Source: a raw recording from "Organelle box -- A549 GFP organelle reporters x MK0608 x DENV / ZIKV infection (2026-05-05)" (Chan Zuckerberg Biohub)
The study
Live human A549 lung adenocarcinoma cells carry one GFP organelle marker and one mCherry virus reporter. Wells combine the antiviral MK-0608 (blocks viral genome replication) or its solvent DMSO with no infection, dengue virus (DENV) or Zika virus, imaged in 3D every 6 h by spinning-disk confocal.

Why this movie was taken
It is one of 16 fields of well C2, uninfected with DMSO, a control; fields may overlap and are not independent replicates. With this marker the only other condition is uninfected with 30 µM MK-0608 (well C3). Top left: GFP-TOMM20 (mitochondrial outer membrane), a maximum projection that may not span the cells' whole depth. Top right: label-free phase, one plane. Bottom left: mCherry pAL40, a DENV infection sensor; from general knowledge, such sensors sit in the endoplasmic reticulum and enter the nucleus when cut by viral protease. Bottom right: merge, GFP green, mCherry magenta. Four frames, at 0, 6, 12 and 18 h after the first; 0.353 µm per pixel. Fluorescence has gamma 0.7 and fixed contrast, and the brightest parts can saturate; bleaching, drift and focus are uncorrected. Cells can move, divide or detach unseen between frames.

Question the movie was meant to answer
Without virus or antiviral, what do the cells, their mitochondria and the sensor signal look like over 18 h, and does anything change?

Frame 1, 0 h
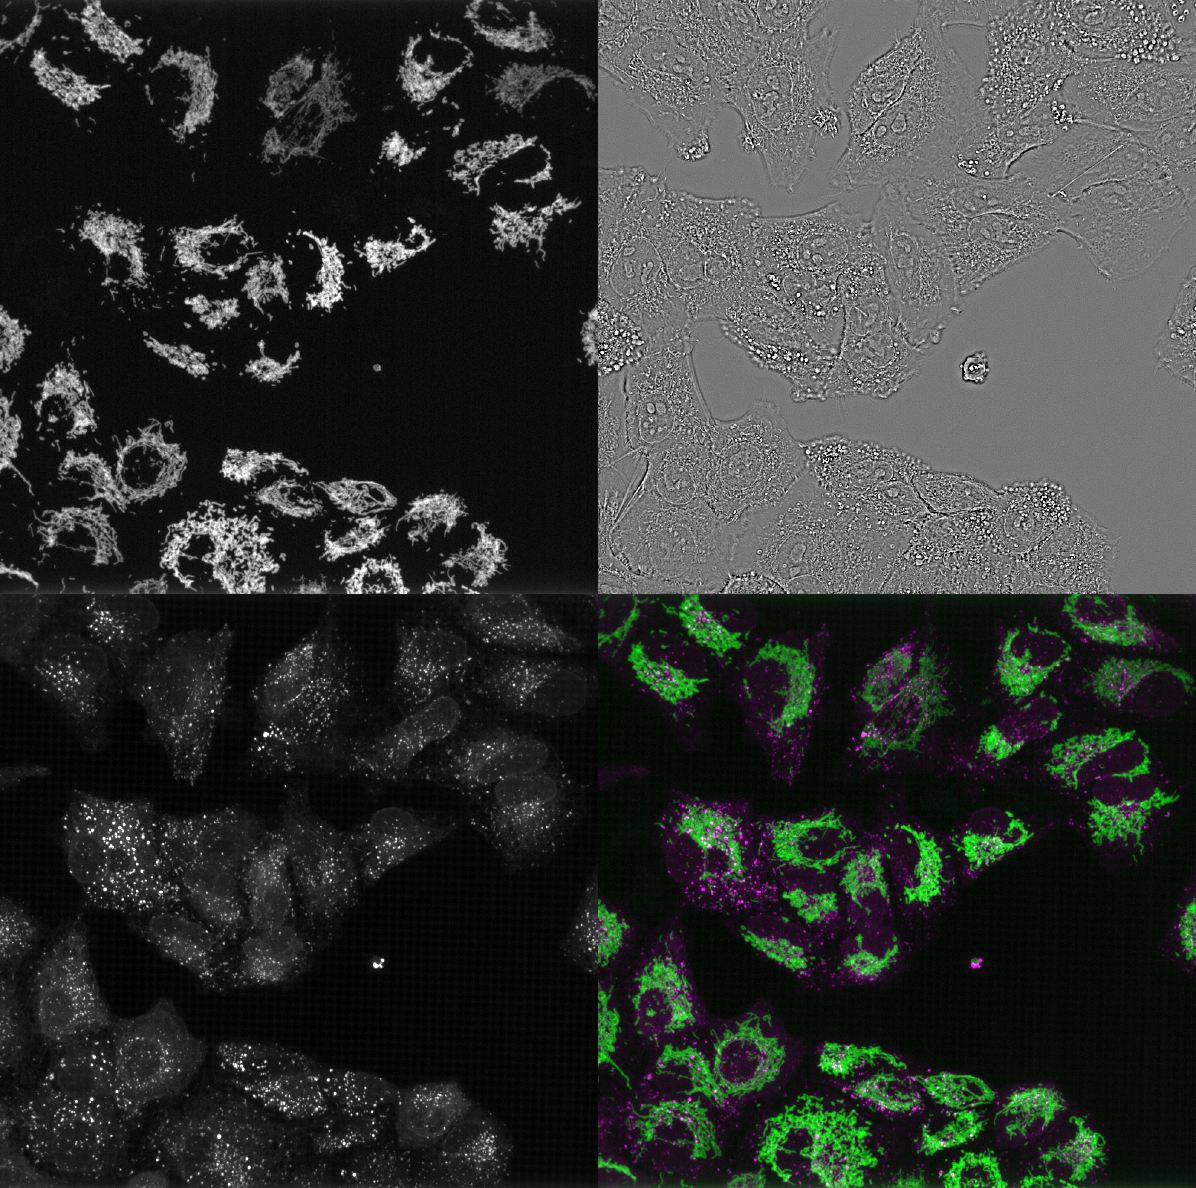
These are A549 lung adenocarcinoma cells with neither virus nor antiviral, so this frame sets the baseline for mitochondrial shape and sensor background. GFP-TOMM20 marks the outer-membrane import machinery. In healthy cells, fusion, fission and transport along microtubules continually remodel the mitochondria. The sensor is expected to sit in the ER and release mCherry to the nucleus only when viral protease cuts it, so any nuclear signal here is background.

The cells are spread and attached in islands with open space between them, so they have room to migrate and divide. Their mitochondria crowd around the nucleus, often to one side, and leave the thin margins sparsely populated. Network shape varies between neighbours: some cells hold long, thin tubules wrapped around the nucleus, while others, including a large cell at the lower edge, have shorter, thicker pieces. Marker expression also differs: one neighbouring pair is dim for TOMM20, and a few cells visible in phase carry almost neither marker.

The sensor is diffuse with many bright puncta. Most nuclei of expressing cells already show a faint signal, typically about as strong as the diffuse signal around them; ER above and below the nucleus or free mCherry could give this without protease. The puncta may be lysosomes, where mCherry resists degradation, or aggregates; one cell in the middle island is packed with them and appears to hold two touching nuclei of unequal size. Refractile granules fill some cells, possibly lipid droplets or other vesicles. One small, rounded body in the gap, rich in mCherry and poor in TOMM20, is probably a dead cell or fragment.

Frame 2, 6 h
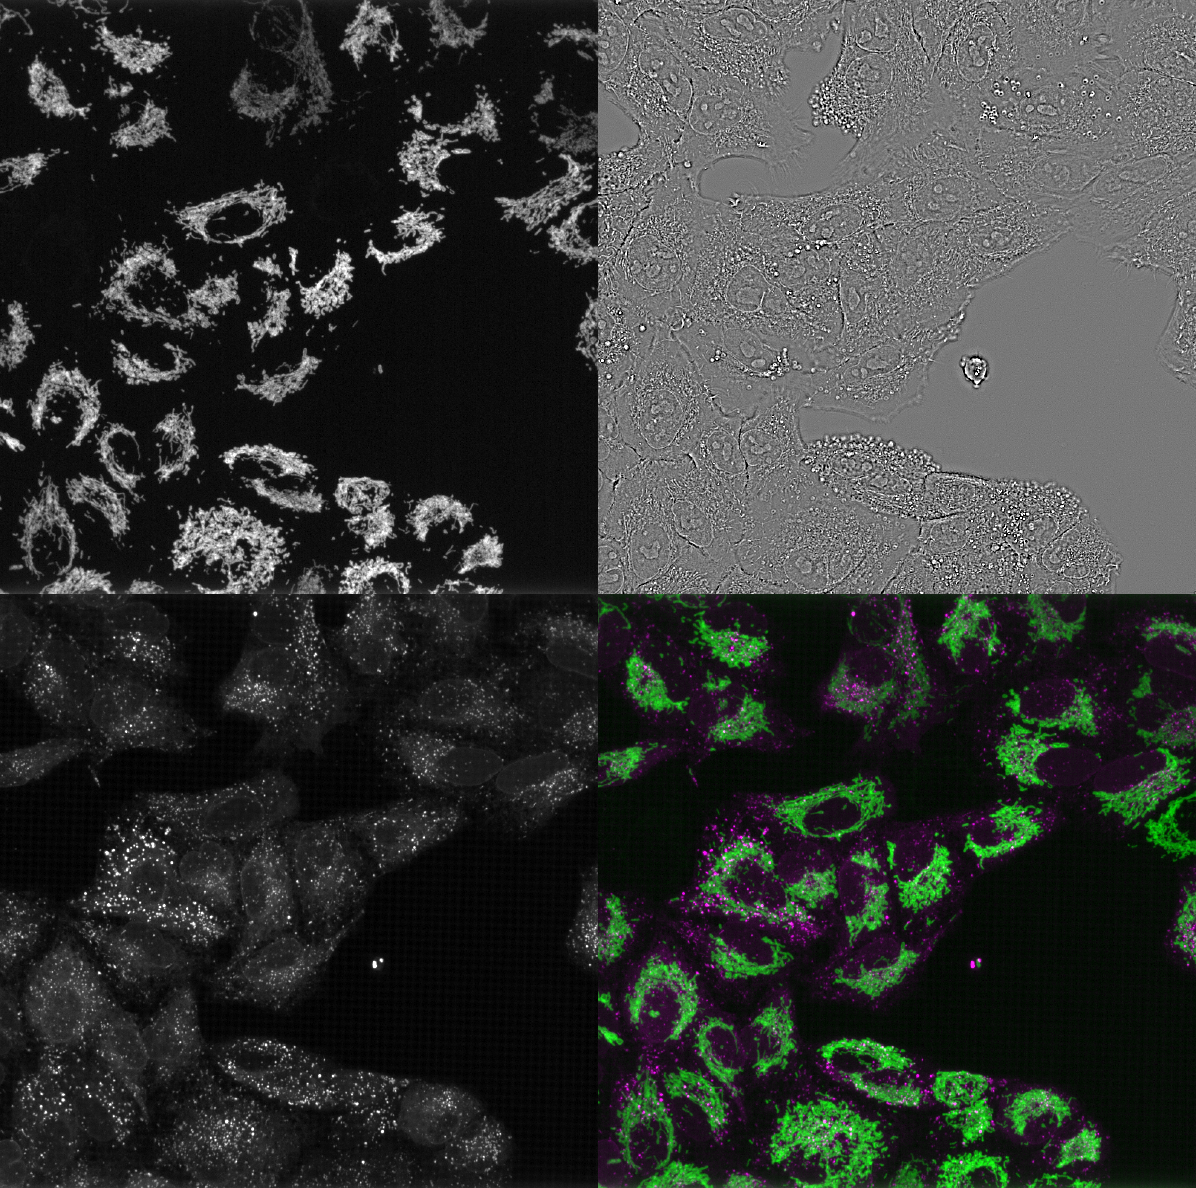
The uninfected cells are migrating and spreading into free space, and the islands are joining up. Cells have filled the notch between the middle and lower-left islands, and the gap above the middle island has been reshaped and partly covered. Along the large open area, one cell now extends a broad, thin lamella, probably pushed out by actin. Its mitochondria stay near the nucleus, so spreading hasn't drawn the bulk of the network forward.

The cells are probably also dividing. In the lower-left island, where one cell with a large nucleus ringed by mitochondria stood, two smaller cells now lie side by side with their mitochondria facing away from each other, while the older neighbours can still be accounted for. This looks like a pair of daughters, although mitosis fell between frames and no rounded cell is caught.

Mitochondrial arrangements have shifted, with one elongated cell now holding a nearly complete ring around its nucleus, but tubular networks persist without general fragmentation. The large lower cell keeps its dense, shorter pieces, and phase shows two abutting nuclei beneath them, so it is probably binucleate. The likely dim pair stays dim, suggesting stable differences between cells.

The sensor remains punctate with only faint nuclear signal, as expected without viral protease. A punctum-rich area remains in the middle island. The small body in the gap hasn't spread or moved noticeably, supporting its reading as dead.

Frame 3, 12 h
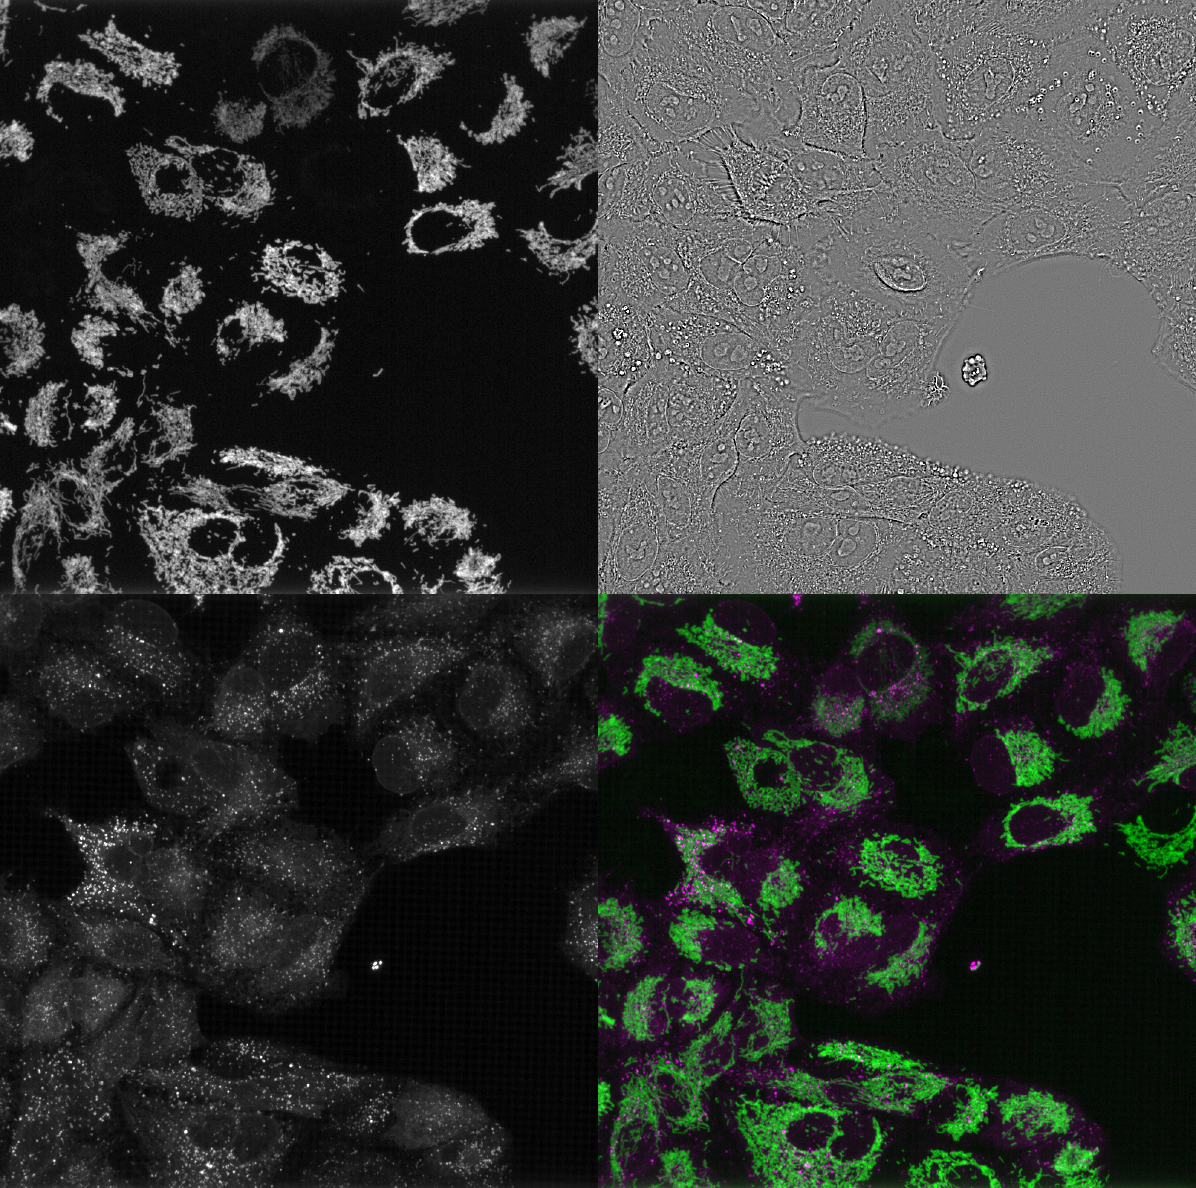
The uninfected cells are proliferating as well as closing space. The upper gap has closed into continuous monolayer, and there one cell has contracted, leaving fine retraction fibres along its former edge. It shows no nuclear outline or nucleoli; instead, a coarse, chromosome-like texture fills a central zone free of mitochondria, where sensor signal falls to about a third of the surrounding cytoplasm. Its mitochondria are short and separate. It is probably entering mitosis, around prometaphase: in other cells, margins retract and leave such fibres as adhesions disassemble at mitotic entry [PMC9106588], and mitotic kinases drive mitochondrial fragmentation [PMC8595210]. In the lower-left island, a single large cell has been replaced by two matching neighbours with similar sensor brightness, probably daughters of a division between frames.

Around the large opening the rim advances only slightly; the lamella gains a few micrometres and cells along the upper rim creep inward. Some cells visible in phase show almost no TOMM20 or sensor, so fluorescence alone undercounts them.

Mitochondrial networks reorganise without field-wide fragmentation. The large lower cell's mitochondria now clearly outline its two nuclei, which favours one binucleate cell. One middle-island cell has shorter, separated mitochondria around a sharply outlined nucleus, but its nucleoli remain visible, so it shows no clear sign of mitosis; local stress or a change in nuclear shape is possible. The dim pair persists.

The punctum-rich cell has narrowed into a spiky shape, but its puncta remain cytoplasmic. No nucleus gains strong mCherry, as expected without viral protease. The small, probably dead body remains in place.

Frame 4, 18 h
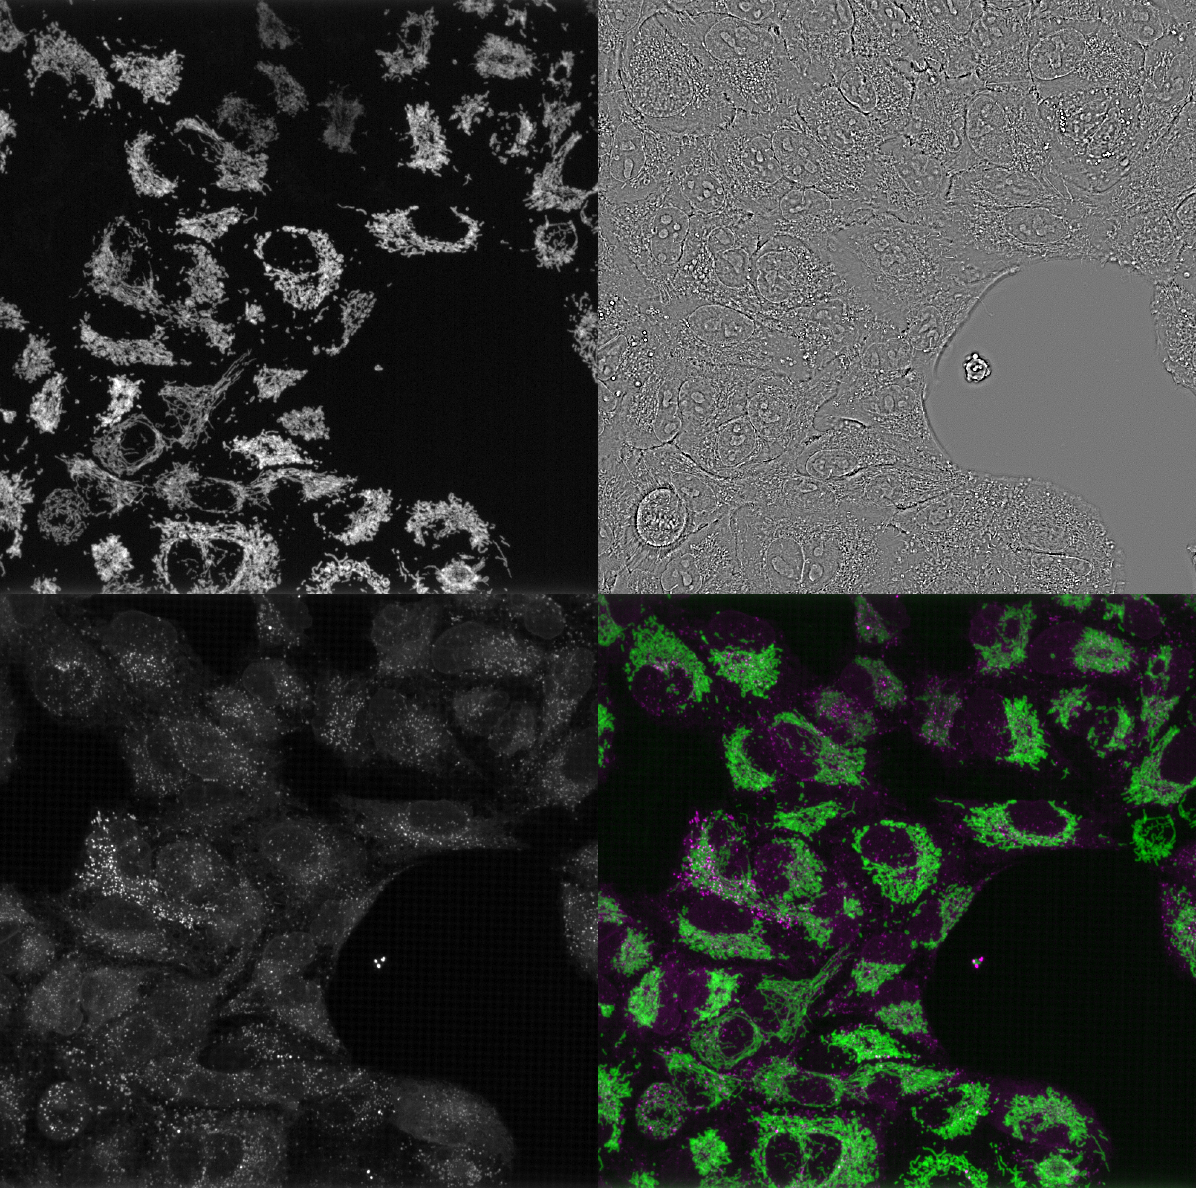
The uninfected cells are still cycling: near the lower-left corner, one cell has rounded up inside a sharp phase boundary, with fine fibres radiating from it and a band-like structure across its middle that is probably chromosomes near metaphase. Its TOMM20 forms a dim, rounded mesh that leaves the band clear, and the sensor is also reduced there while its puncta fill the cytoplasm, as expected when mitosis removes the interphase layout.

Probable daughters appear elsewhere. Where the contracted cell lay beside one neighbour, there are now three spread cells with ordinary nuclei, and its retraction fibres are gone, as if it divided and its daughters respread. At the upper right, a granule-rich cell has given way to two small, closely apposed cells amid the same kind of granules. Four dim-TOMM20 cells now lie around where the dim pair was, more likely through division than arrival. No cleavage furrow is caught.

Cells have also filled the cleft between the middle and lower islands, shifting its inner end by about 45 µm. The sheet meets the opening along a smooth, concave edge, a shape its upper rim already had. In other epithelia, concave edges favour actomyosin purse-string movement [PMC12527913], though tension isn't measured here. The remaining margins barely move.

The middle-island cell with separated mitochondria, if the same cell, now has a broader perinuclear network and a less sharply outlined nucleus, so the change hasn't progressed to rounding or collapse. The lower cell's mitochondria still frame two nuclei, favouring binucleation.

The sensor shows no rise in nuclear mCherry, while its bright puncta have become fewer. Over 18 h, cells rearrange and divide without field-wide mitochondrial fragmentation or sensor activation.

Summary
These uninfected, solvent-treated A549 cells maintain a living, proliferating, remodelling epithelium. Lamellae probably driven by actin carry cells into free space, while fusion, fission and microtubule transport are expected to keep rearranging the mitochondria. At 0 h the cells formed separate islands, with mitochondria crowded around the nuclei and sparse at the margins. By 6 h the islands were joining, a broad lamella, nearly free of mitochondria, had entered the opening, and a probable daughter pair had replaced one cell. By 12 h the upper gap had closed, another probable daughter pair had appeared, and one contracted cell with retraction fibres was probably entering mitosis. By 18 h that cell had apparently divided, the cleft between the middle and lower islands had filled, the remaining opening had a smooth concave edge, and another cell had rounded up, probably near metaphase. Countable nuclei rose from roughly 40 to the mid-50s and cell-free area fell by about half; division probably supplied much of this, with arrival possible. Mitochondrial networks changed shape in individual cells without field-wide fragmentation. The sensor stayed largely punctate in the cytoplasm, with diffuse nuclear signal about as strong as nearby cytoplasm that did not rise, as expected if no viral protease cuts it.

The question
The movie answers it partly. All four frames show attached cells with mostly perinuclear, tubular-to-short mitochondria and no strong nuclear sensor signal. What changes is cell arrangement and number: gaps close at 6, 12 and 18 h, mitotic-looking cells appear at 12 and 18 h, and probable daughter pairs appear by every later frame. Bright sensor puncta fall to about a third by 18 h while the diffuse signal holds steady. They also fall in three other fields of this well and in one field given MK-0608, so the decline is not special to this field or to the solvent. Dilution by division, turnover, or bleaching of long-lived puncta while new sensor refills the diffuse pool could each produce it. One field every 6 h cannot measure mitochondrial dynamics, division rate or survival. It also cannot show how MK-0608 or virus would act, or that the sensor would respond to infection.

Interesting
1. The opening closes unevenly. Cells fill the cleft beside the middle island by about 45 µm between 12 and 18 h, while the granule-rich lower island's outer edge stays within about 5 µm from 0 to 18 h. The smooth concave edge could reflect an actomyosin cable, as in other epithelia [PMC12527913]. The uneven advance is clear; the mechanism is a guess. Actin and myosin imaging with myosin inhibition would test it.

2. Dim-TOMM20 cells lie together: two from 0 to 12 h, four at 18 h. This could be a clone inheriting low marker expression. I am fairly sure of the pattern, less of the lineage, since one could have entered from outside the field. Frequent imaging with a nuclear label would trace descent, and an endogenous TOMM20 stain would separate low marker expression from low mitochondrial mass.

3. One middle-island cell keeps dense sensor puncta at every time point, and two touching, unequal nuclei accompany them throughout, which supports its being a single cell. The puncta may be lysosomes, since mCherry persists there [PMC3931630], or aggregates. Persistence is clear; puncta identity is uncertain. LAMP1 staining and lysosomal inhibition would distinguish these, and show whether puncta confound infection scoring.

